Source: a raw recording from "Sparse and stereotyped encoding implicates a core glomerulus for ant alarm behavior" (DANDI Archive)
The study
The authors image the antennal lobe, the brain's first smell centre, in living clonal raider ants (Ooceraea biroi) by two-photon microscopy while giving one odour, and ask how alarm pheromones are represented across glomeruli and how alike this is between individuals.

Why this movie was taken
It is one of many recordings with alarm pheromones, general odorants or paraffin oil; this is a negative control, paraffin oil alone, given from 2.3 to 7.3 s. The ant is a worker, 97-104 days into adulthood. Olfactory sensory neurons express GCaMP6s (brighter when calcium rises); their axons end in the glomeruli. Right antennal lobe; up is lateral, right is anterior, though the picture may be rotated or mirrored. Left panel: fluorescence, dim planes brightened. Right panel: largest rise among the planes over the first two volumes, black 0% or less to white +150%; falls are not shown, and movement or depth drift can cause speckle, patches or bright edges. Each frame is a maximum projection of 8 of 33 planes, 15 µm apart (35-140 µm deep). 40 frames, 0 to 47.18 s, 0.83 volumes per second; 0.385 µm per pixel. Sideways movement was cancelled; depth drift and bleaching were not corrected.

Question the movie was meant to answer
What, if anything, changes in antennal lobe fluorescence during and after paraffin oil alone, and where?

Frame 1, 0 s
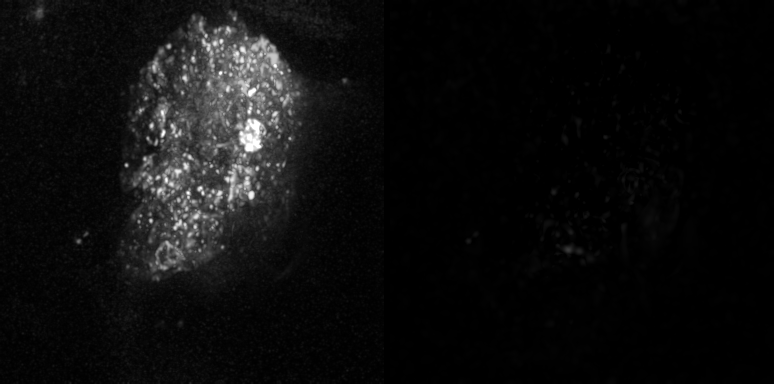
The antennal lobe is unstimulated, about 2 s before the paraffin oil reaches the antenna. Olfactory sensory neurons in the antenna send their axons here, and those expressing the same receptor generally converge on one glomerulus, where they contact projection neurons and local interneurons. Clonal raider ants have roughly 500 glomeruli (PMC11265976), so an odour can be encoded by which ones are activated. Only the sensory axons carry GCaMP6s, so the signal reports calcium in the input to the lobe, not its output. When an odour opens the receptors, spikes reach the terminals and calcium enters, brightening the matching glomeruli. Paraffin oil is the odour solvent, so this trial tests what the carrier and its delivery evoke on their own.

Resting fluorescence fills the lobe with fine puncta, probably axonal swellings and terminals, though some could be autofluorescent or aggregated material in this old worker. A ring-like outline near the medial end is probably the labelled rim of a glomerulus. One compact, clustered patch toward the anterior side is far brighter. Expression or axon density could explain that, but in two other recordings from this ant a matching patch starts dimmer and brightens for tens of seconds after the alarm pheromone 6-methyl-5-hepten-2-one, so some of its brightness may be leftover calcium from an earlier stimulus. The response map is almost empty, as expected because this volume helps define its own baseline; the faint medial specks fit noise or slight movement.

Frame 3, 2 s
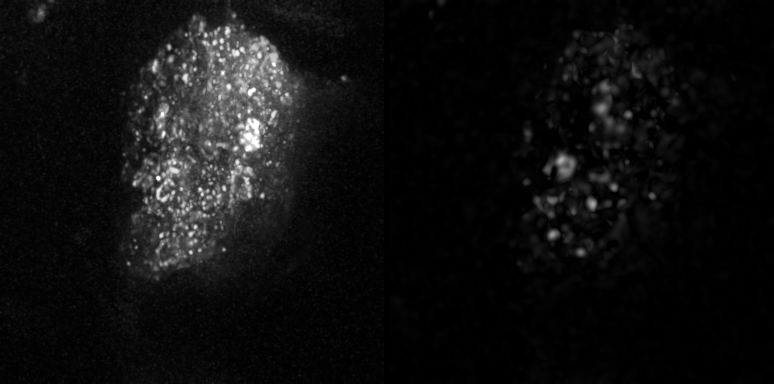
The lobe most likely shifts in depth around the time the paraffin oil is due, so this first burst of apparent signal cannot be read as an odour response. The tissue was already moving before the oil: at 1 s a speck medial to the lobe brightens and a punctum appears near the posterior edge. The map could hardly show this, because the first two volumes are its own baseline, so any movement would first stand out at 2 s. Then patches and dots rise across the medial half and central lobe. At the same time the anatomy changes: the speck vanishes, the ring-like rim at the medial end fades, another rim appears more laterally, many puncta are replaced, and the bright anterior cluster changes shape. Calcium entry would brighten terminals in place; it would not swap one set of structures for another. Fluorescence over the whole lobe rises by only about 1%.

The brain probably moved, perhaps because the ant contracted muscles or reacted to the delivery, though spontaneous movement is equally possible. The two broader rises, one central and one near the posterior edge, are about glomerulus-sized, the posterior one some 7 µm across, so real calcium entry there remains possible. Whether they outlast the shift and fade after the oil ends will be more informative.

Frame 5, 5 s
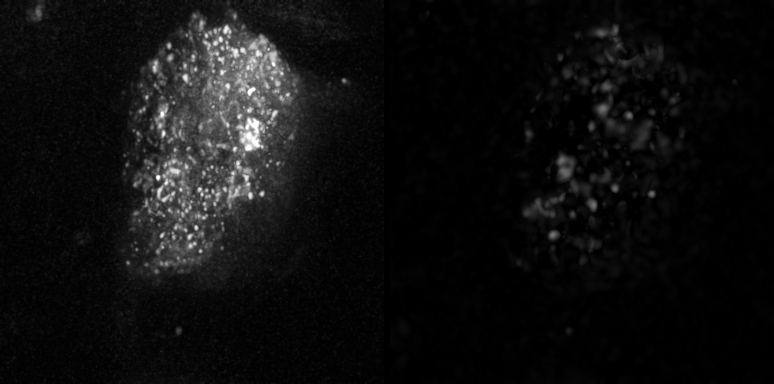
The sensory input still shows no coordinated response with the oil about halfway through delivery. The map barely changes at 4 s, so the earlier onset step has persisted. By 5 s the posterior patch and central chain are weaker and reshaped, although the oil is still flowing. Receptor adaptation or presynaptic inhibition by local interneurons could reduce calcium in the terminals, but the tissue is moving too: the speck medial to the lobe, lost at 2 and 4 s, is bright again at 5 s, and the lobe's anatomy has begun to resemble rest once more. The lobe has therefore probably started back toward its resting depth, unevenly, because the ring-like rim at the medial end has not yet recovered.

Two broader, faint rises are newer: one at or beside the bright anterior cluster, clearest at 4 s and fading by 5 s, and one at the posterior-medial edge by 5 s. The anterior rise is smooth and about glomerulus-sized, making weak calcium entry plausible, perhaps from oil volatiles. However, the cluster itself does not brighten in the fluorescence, and a slight depth shift beside such bright tissue could produce the same rise. Small isolated dots that stay bright fit puncta brought into view by the shift better than activation of whole glomeruli.

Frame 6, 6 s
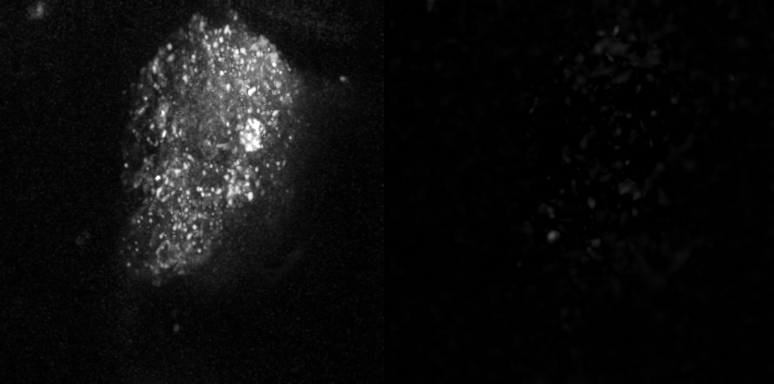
The lobe has most likely moved back to its resting depth, and with it nearly all of the apparent activity disappears while paraffin oil is still being delivered. The posterior patch, the central chain and the anterior rise fade together within one volume. Meanwhile the anatomy reverts: the ring-like rim, probably one glomerulus, is visible again at the medial end, and the bright anterior cluster regains its compact, rounded form.

GCaMP6s generally loses its signal slowly after strong calcium entry, and neither receptor adaptation nor presynaptic inhibition would restore the earlier anatomy. The shared collapse therefore favours movement, and the anterior rise I called plausible calcium entry at 5 s now looks more like displacement, though a brief, weak response hidden beneath it cannot be excluded.

One compact posterior-medial spot outlasts the rest, dimmer than before. It is smaller than the glomerulus-sized patches, so it is probably a single punctum still slightly out of register. Faint rises at the lateral end and anterior-medial margin are near noise level.

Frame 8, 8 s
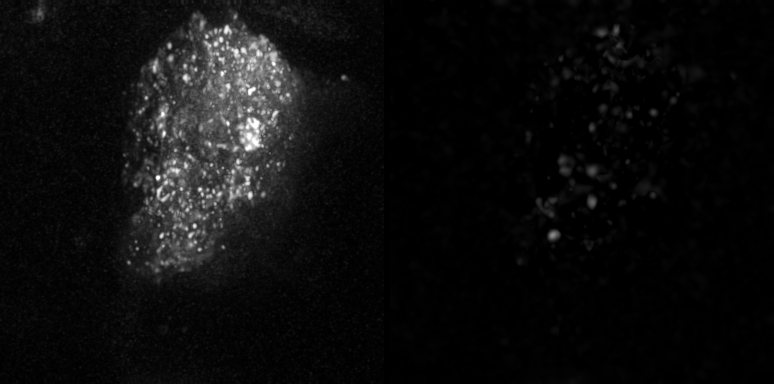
The lobe probably shifts in depth again just after the paraffin oil ends, with no convincing sign that its sensory axons fire together. At 7 s, about when delivery stops, the lobe is still near its resting depth and the map holds only scattered small spots. By 8 s several spots strengthen in the posterior-medial half while the anatomy changes with them: the ring-like rim at the medial end weakens, curved outlines appear farther lateral on the posterior side, and an isolated bright speck medial to the lobe nearly vanishes.

A compact central spot, under 4 µm across, is also clear for the first time. Some olfactory neurons in other insects fire when an odour stops, so an off response in a few terminals is possible there, but an off response would not rearrange rims or dim a speck outside the lobe. Whether the spot outlasts this displacement will help to decide. The posterior-medial spot dims at 7 s and recovers at 8 s, supporting a punctum moving in and out of register. Shifts near both onset and offset could be the ant reacting to the delivery. However, in a related study from this system the stimulus stream is redirected rather than switched on and off (PMC11265976), so airflow should change little, and coincidence is possible.

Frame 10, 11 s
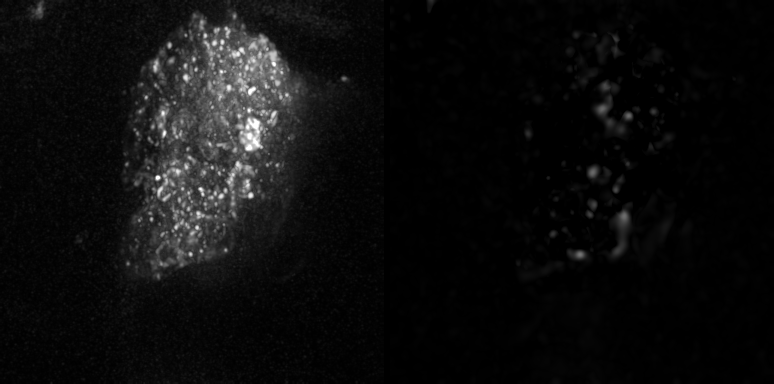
The lobe most likely moves again, further or in a new direction, nearly 4 s after the paraffin oil ends. At 10 s its map is quieter, and the posterior-medial spot has faded to a small remnant. By 11 s an elongated rise runs along the anterior-medial margin, a compact one sits at the medial edge, and a chain of rises returns in the lateral-central lobe.

The marginal band follows the lobe's border, which now looks sharper and straighter medially, and faint streaks extend into the tissue beyond it, where few labelled terminals are evident. Those streaks had already begun at 10 s. Sensory axons activated by odour would brighten within their glomeruli, so tissue sliding through the imaged planes explains this better.

The central chain is broad enough that calcium entry into a few glomeruli remains possible, but its appearance alongside the edge signals favours movement. The bright anterior cluster shows no clear rise.

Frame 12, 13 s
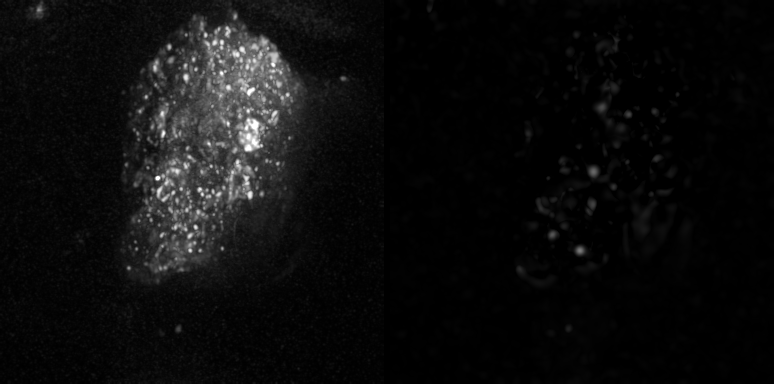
The lobe keeps shifting about 4–6 s after the paraffin oil ended, and its sensory axons still show no coordinated activation. The marginal band collapses by 12 s while the central chain persists and a lumpy posterior patch appears beside it; by 13 s both of these have weakened, leaving mainly compact spots. In the same volume the bright speck reappears in the tissue medial to the lobe, so displacement explains these changes together. The movement is not uniform, however: the compact spot at the medial edge and the punctum at the anterior-medial corner, which came up at 11 s along with the band, are still there at 13 s.

The chain's fading over a volume or two could also fit GCaMP6s decay after modest calcium entry. However, it has now appeared in much the same place during separate shifts, so it probably marks tissue that brightens whenever the lobe is displaced. The central spot that emerged at 8 s behaves differently, holding nearly steady through every shift since. That makes it a better candidate for a small, lasting calcium rise, though a lasting change in depth could also hold it.

The lobe has not fully returned to its resting position: streaks beyond the anterior-medial margin persist, and a faint arc follows the medial-posterior tip. The remaining posterior-medial spots are probably out-of-register puncta.

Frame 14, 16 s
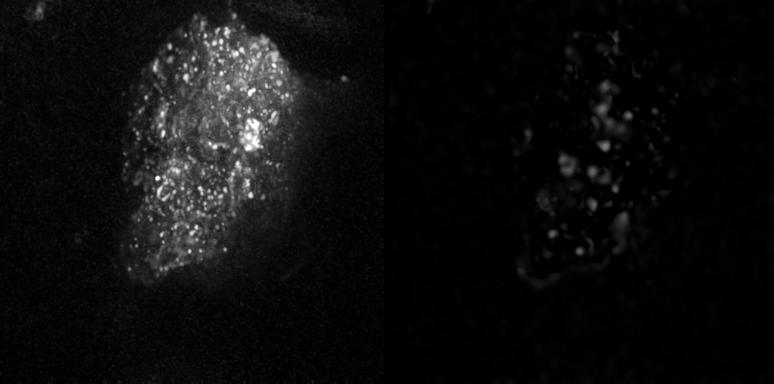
The lobe is probably displaced again 8–9 s after the oil ended, but one bead in the central lobe also brightens abruptly and may report calcium in a single glomerulus. At 15 s the compact posterior-medial spots and the medial arc weaken, leaving the chain, the steadier central spot and a posterior-edge spot. By 16 s the posterior-medial spots are back, the central chain and lumpy posterior patch strengthen, and a band again lines the anterior-medial margin, joined by an arc around the medial tip. Meanwhile the speck in the tissue medial to the lobe disappears. This repeats much of the combination at 11–12 s, supporting my view that the chain marks tissue sensitive to displacement.

The new rise is different. The bead, just below the chain and under 4 µm across, was absent from the map at 15 s and was not raised in the earlier shifts of 11–12 s. It rises largely in place, at the edge of what looks like a glomerulus about 10 µm across, gaining more than half its fluorescence in one volume. Spontaneous firing of those axons is therefore possible, though a rim tilting into the imaged planes could do the same; its persistence will help to decide.

Recurrence of the displacement without new stimulation weakens the idea that the delivery drives each shift. Spontaneous muscle contractions, or pumping of the gut or haemolymph, are possible causes. The bright anterior cluster still shows no clear rise.

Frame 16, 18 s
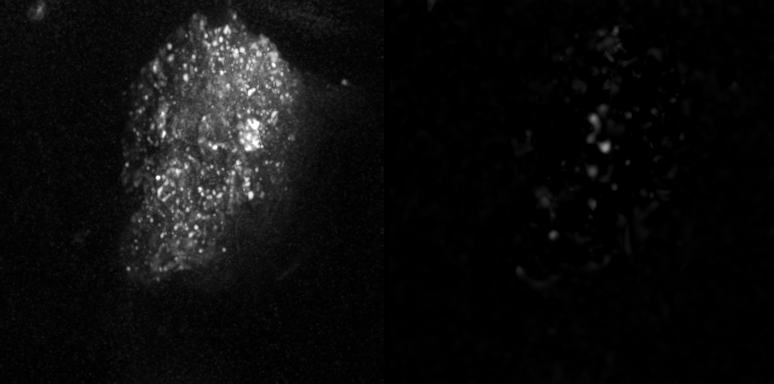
The lobe probably settles part of the way back toward its resting depth, 9–11 s after the oil ended, while a local rise at the edge of one central glomerulus outlasts the movement. The broad lateral part of the central chain weakens first, by 17 s, while the posterior patch and anterior-medial band largely hold. By 18 s these two have mostly gone, the band leaving only thin streaks. The arc around the medial tip does the opposite, almost vanishing at 17 s and faintly returning at 18 s. One uniform change in depth would hardly produce these different timings, so the tissue probably tilts or deforms as it moves.

The bead that lit up at 16 s is brighter at 17 s and almost undiminished at 18 s, although the tissue around it has changed position. A second, hook-shaped rise joins it along the same curved outline at 17 s, as if the rim of a single glomerulus were brightening. A fast rise held over several volumes suits calcium entry followed by slow GCaMP6s decay better than the flickering chain does. However, the outline itself becomes more visible, so a lasting tilt that brings this rim into the imaged planes is about as likely. With no odour present, any calcium here would be spontaneous or a very late effect, confined to one glomerulus. The sensory axons elsewhere show no coordinated response.

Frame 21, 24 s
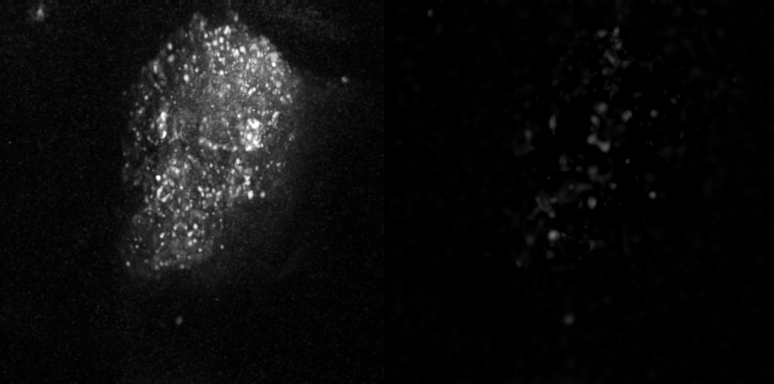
The lobe probably rocks between two positions, 12–17 s after the oil ended, while its sensory axons still show no coordinated response. At 21 and 23 s a smooth rise lines the anterior-medial margin and the speck in the tissue medial to the lobe is missing. At 22 and 24 s that rise vanishes, the speck reappears, and a second punctum appears beside the one just medial to the bright anterior cluster. GCaMP6s calcium signals would hardly trade places like this, with a speck outside the lobe joining in.

The earlier "separate shifts" may therefore be samples of one rhythmic movement, perhaps gut or haemolymph pumping. With a volume only every 1.2 s, its true rate cannot be read.

The central hook persists through both positions, dimming early and then holding. It could mark a lasting displacement or a weak calcium rise, but a broad patch beside it at 22 s fades by the next volume.

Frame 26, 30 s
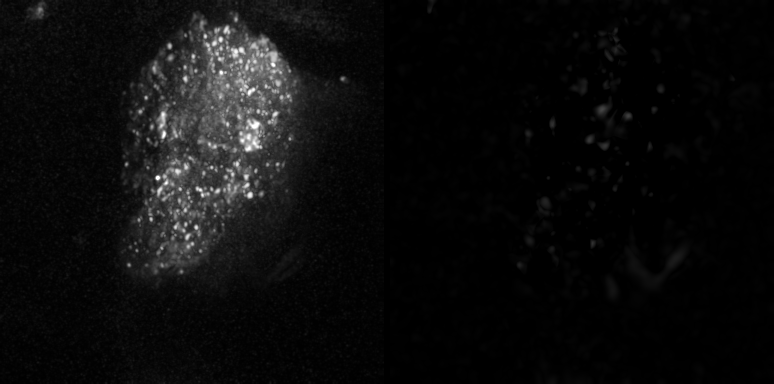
The lobe keeps moving 17-23 s after the oil ended, while its sensory axons show no delayed, coordinated activation. The clearest new signal lies outside the lobe: a faint V in the tissue beyond its anterior-medial margin, absent at 25 and 27 s, present at 28 s, weak at 29 s and stronger at 30 s. Faint streaks appear there in the fluorescence too, where few labelled terminals are evident, so this is probably a trachea, sheath or muscle sliding into the imaged planes.

Within the lobe, the posterior-medial spot stays bright through 29 s and nearly vanishes at 30 s, while the beaded rim of a probable glomerulus beside the bright anterior cluster softens. The central hook weakens but persists, so weak calcium there is not excluded.

The medial speck is lost at 25 and 27 s, barely returns, then goes again, while the V follows a different course. My two-position rocking was therefore too simple; tilting or slow drift probably adds to it.

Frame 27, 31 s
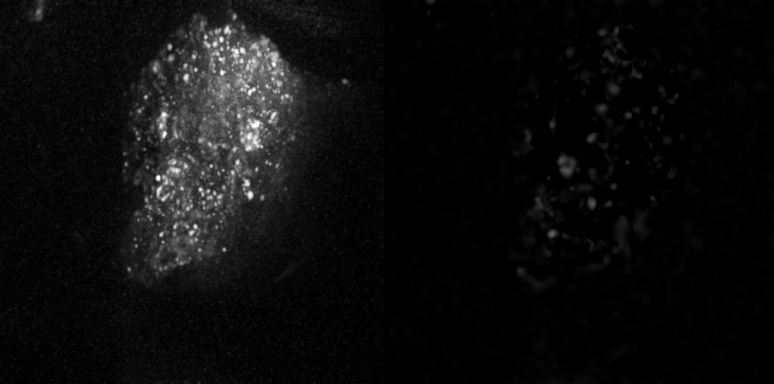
The lobe most likely swings back toward the displaced position of 11 and 16 s, about 24 s after the oil ended, again without coordinated activation of its sensory axons. The V in the tissue beyond the anterior-medial margin all but disappears in one volume, while two smooth bands return along that margin, an arc curves around the medial tip, and the posterior-medial spot recovers. Outside tissue leaving as the lobe's border brightens is what sliding through the imaged planes would produce.

The lumpy posterior patch is also back, now the strongest rise and resolved as a lobed ring with a dimmer centre. It matches curved rims that sharpen in the fluorescence there, so it is probably the labelled shell of a glomerulus entering the planes. It is glomerulus-sized, so a spontaneous calcium rise is possible, but its return with the band and spot favours displacement. The central hook persists, and the bright anterior cluster shows no clear rise.

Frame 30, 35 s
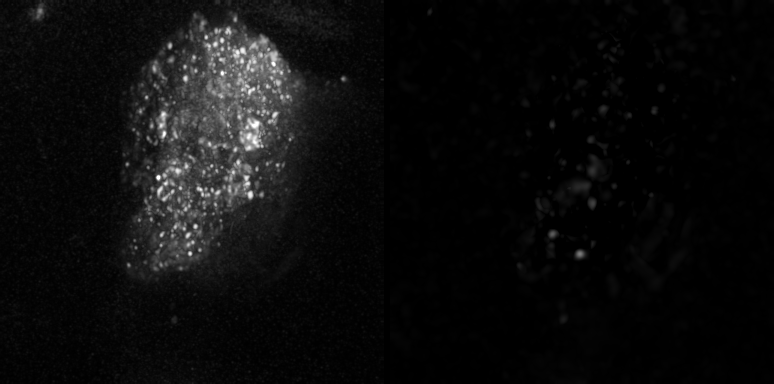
The lobe most likely rocks between its two positions again, 26–28 s after the oil ended, and its sensory axons show no lobe-wide activation. The lobed ring in the posterior patch vanishes at 33 s, returns more weakly at 34 s and goes again at 35 s. The anterior-medial band largely follows it, while a compact spot near the medial edge does the reverse and is strongest at 35 s, matching a bright punctum there. Such alternation supports my reading of the ring as a glomerular shell sliding through the imaged planes rather than spontaneous firing. By 35 s the speck medial to the lobe and the faint streaks in the tissue beyond its anterior-medial margin are back too.

Two smooth, roughly glomerulus-sized rises in the central and posterior-medial lobe behave differently, building from 34 to 35 s although the position reverses. Spontaneous calcium entry is therefore possible, but so is slow drift or tilt, and their persistence will be the better test.

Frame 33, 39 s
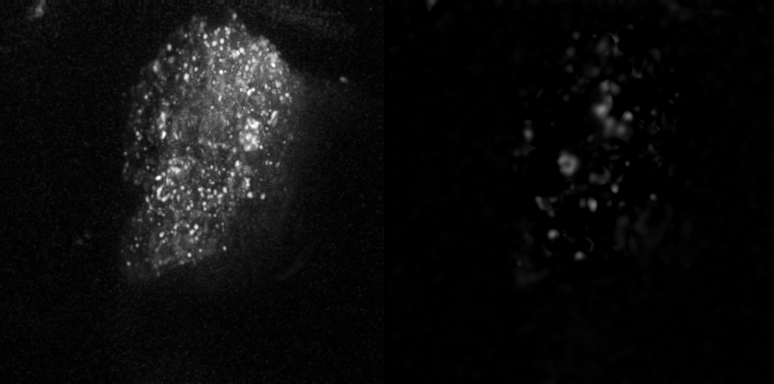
The lobe probably swings part of the way back toward its resting depth and is then strongly displaced again, 29–32 s after the oil ended; a late rise confined to a few glomeruli cannot be excluded. At 36 s nearly all apparent activity drops away, helped by the lobe's gradual dimming, which biases the map downward. Of the two smooth rises I flagged at 35 s, the posterior-medial one disappears within that volume, quicker than GCaMP6s would usually decay, while the central one persists, then weakens by 38 s. Modest calcium entry could explain that course, but so could drift.

The lobed posterior ring re-forms at 38 s and is strong by 39 s, when the lateral-central chain also brightens abruptly. Both lie where they appeared during earlier displacements, and the speck medial to the lobe vanishes as they peak, favouring movement. A faint band returns along the anterior-medial margin with them, so ring and band again go together, as they did at 31 s. Beside it, outside tissue shows forked streaks, but these hug the lobe's border, about 20 µm from where the V stood at 30 s. Different outside tissue therefore enters the imaged planes in different displacements, so the lobe probably moves along more than one axis.

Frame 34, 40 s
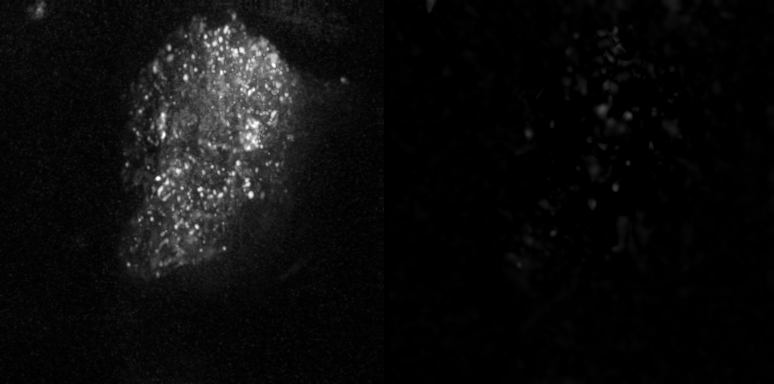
The lobe most likely swings partly back toward its resting depth about 33 s after the oil ended, taking most of the apparent activity with it, and its sensory axons show no sign of a late, coordinated response. The lobed posterior ring, strong at 39 s, is essentially gone one volume later. That is faster than GCaMP6s would usually decay after strong calcium entry, and a ring-like rim is again visible at the medial end, so a glomerular shell leaving the imaged planes remains the better explanation.

The lateral-central chain dims but keeps its shape. Slow decay after modest calcium entry could look like this, but so could incomplete return to register. The band along the anterior-medial margin also persists while the forked streaks just outside it weaken, which suggests residual tilt or drift. A faint, smooth rise appears between the anterior cluster and the nearby margin; weak calcium entry is possible, but a single volume cannot separate it from movement.

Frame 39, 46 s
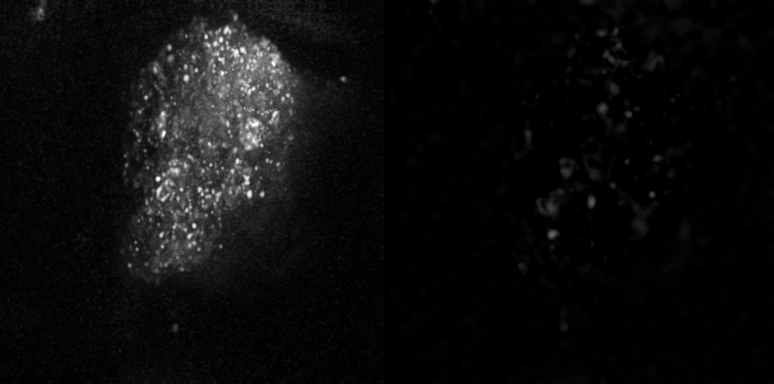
The lobe most likely moves partway toward its resting depth once more and is then displaced again by 46 s, about 39 s after the oil stopped, with no coordinated late response in its sensory axons. The lateral-central chain holds through 42 s, all but vanishes at 44 s, and is back in the same places at 45–46 s. It neither decayed gradually nor faded just once, so my suggestion at 40 s of slow GCaMP6s decay now looks unlikely. The faint rise beside the anterior cluster has also gone by 42 s. The near-empty map at 44 s does not mean full return to rest: an arc along the medial-posterior tip strengthens just then, and the lobe has dimmed overall.

As the chain returns, a forked streak forms just beyond the anterior-medial margin, the posterior ring and the posterior-medial edge strengthen, the companion punctum medial to the bright cluster reappears, and the speck outside the lobe brightens at 46 s. Such joint changes inside and outside the lobe favour tissue moving through the imaged planes.

So far, paraffin oil has evoked no convincing glomerular response, though weak local calcium changes could be hidden beneath this movement.

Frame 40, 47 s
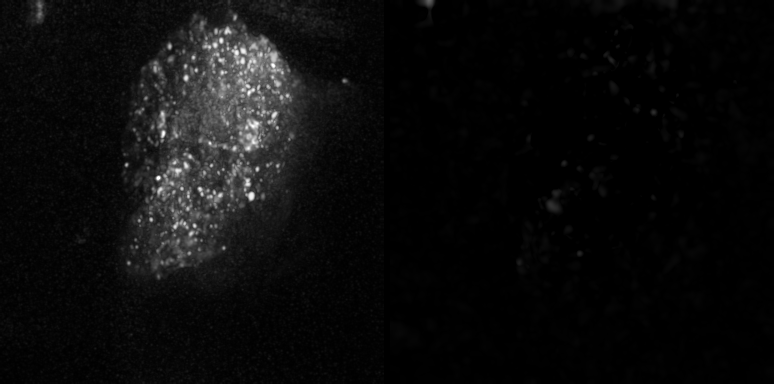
The lobe most likely moves again in the final volume, about 40 s after the oil ended, and its sensory axons show no coordinated activation. The lateral-central chain, the central spot, the lobed posterior ring and the posterior-medial spot nearly all fade within one volume, and the forked streak outside the lobe disappears with them. The speck medial to the lobe and the companion punctum near the bright anterior cluster also vanish, while the medial border sharpens. Loss of signal inside and outside the lobe together again fits displacement better than falling calcium. The one smooth patch that persists, dimmer and more compact, is at the posterior-medial edge, so weak local calcium remains possible there. Tissue far beyond the posterior-lateral side, which had been faintly raised for several volumes, is now at its strongest, suggesting residual movement.

The most sustained change is one the map hides: since the start the bright anterior cluster has lost well over a third of its fluorescence, the rest of the lobe about a fifth. If the cluster began with leftover calcium from an earlier odour, this could be its slow decay. Bleaching and depth drift are at least as likely, since some of the brightest patches in two other ants given only paraffin oil fade similarly. The trial thus ends with no convincing response to paraffin oil.

